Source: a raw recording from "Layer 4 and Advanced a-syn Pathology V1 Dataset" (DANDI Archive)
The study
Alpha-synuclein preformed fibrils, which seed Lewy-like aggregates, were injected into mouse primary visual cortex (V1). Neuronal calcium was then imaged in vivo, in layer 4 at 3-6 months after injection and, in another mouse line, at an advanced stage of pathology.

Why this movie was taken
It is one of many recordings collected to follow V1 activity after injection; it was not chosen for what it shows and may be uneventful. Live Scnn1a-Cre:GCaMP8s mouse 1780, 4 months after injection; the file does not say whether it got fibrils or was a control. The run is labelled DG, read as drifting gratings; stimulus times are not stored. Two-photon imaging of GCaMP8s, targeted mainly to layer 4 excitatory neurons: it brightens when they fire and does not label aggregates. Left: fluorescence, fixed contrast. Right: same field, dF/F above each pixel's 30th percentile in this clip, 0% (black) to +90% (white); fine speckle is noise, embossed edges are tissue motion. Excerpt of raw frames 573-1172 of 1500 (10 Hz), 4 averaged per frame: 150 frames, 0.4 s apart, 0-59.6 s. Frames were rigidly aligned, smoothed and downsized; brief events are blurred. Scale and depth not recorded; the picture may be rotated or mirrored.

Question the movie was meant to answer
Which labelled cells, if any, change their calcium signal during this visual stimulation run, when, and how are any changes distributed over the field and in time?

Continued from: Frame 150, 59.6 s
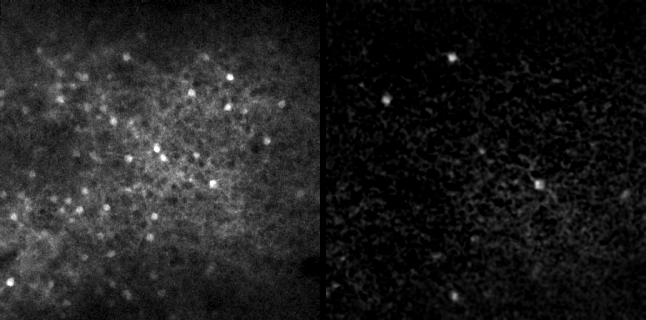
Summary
Layer 4 excitatory neurons fire when thalamic and local inputs drive them. Calcium enters, GCaMP8s brightens, and clearance dims it again. Here firing stayed sparse and mostly staggered, passing among a few scattered neurons over a minute. The soma right of centre was the exception: its calcium rose about every 4 s from start to end, strongly at 27.2-28.0 s and weakly near 39 and 52 s. The strong lower-left neuron held the display limit from 16.4 to 20.0 s, fired again near 22-24, 28-30 and 39-42 s, then stayed at or near the limit for almost 3 s from 45.6 s before clearing its calcium by 52.0 s. Upper-left and left-side cells dominated around 35 s, and the bright upper soma at 39-42 s. After a quiet stretch near 52 s, a few separate cells resumed firing. Several strong bursts lit adjoining processes, probably dendrites. Field-wide haze rose and fell repeatedly, margins included and without a 4 s period, often with tissue motion or apparent focus changes, so no synchronous population event was established.

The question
The movie answers this largely. A minority of labelled cells, roughly 20 of about 190 visible somata, change their calcium signal clearly, in recurrent bursts lasting from under a second to several seconds. The lower-left neuron (17.6 and 48.4 s), the upper-left corner and left-side cells (35.6 s), and the soma right of centre (0.0, 27.2 and 59.6 s) are the best examples. Active cells are scattered, although the left side contributes several strong ones. Only the soma right of centre shows a convincing regular rhythm, with a period of 4.0 s. Cells with this period also appear in two other grating runs of this mouse and one of another mouse, but not in a spontaneous run from a third, so it probably follows the grating schedule. The other bursts cannot be tied to a grating without stimulus times, and without treatment identity none can be linked to pathology. Weak changes near 16.0, 50.0 and 58.0 s are unreliable because of motion or focus.

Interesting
1. The soma right of centre kept its 4 s beat for about 15 cycles but varied greatly in strength. A broadly tuned cell answering each grating, strongest near its preferred direction, would do this. In other work layer 4 cells respond to gratings more often than superficial ones, with broader tuning [PMC7092962]. I am confident of the period, fairly confident of a visual cause. The stimulus log, or the same cell under a grey screen, would decide. Its apparent alternation with the bright upper soma was no more than chance.

2. The lower-left neuron held very high calcium for seconds and cleared it slowly (16.4-21.6, 45.6-52.0 s). Its lower-left neighbour followed a similar course, suggesting shared input. Prolonged spiking is likely; slow calcium clearance is possible. I am confident of the duration, not the cause. Simultaneous cell-attached recording would separate them, and comparing decay times between fibril and control mice would test a link to pathology.

3. The paired central somata stayed bright in raw fluorescence throughout, rarely rising more than about 15%. High expression or steadily raised calcium could explain this, since the percentile baseline hides constant activity. The brightness is clear, the cause unknown. Calcium-independent excitation (near GCaMP's isosbestic point), lifetime imaging or a co-expressed red reference could distinguish them.

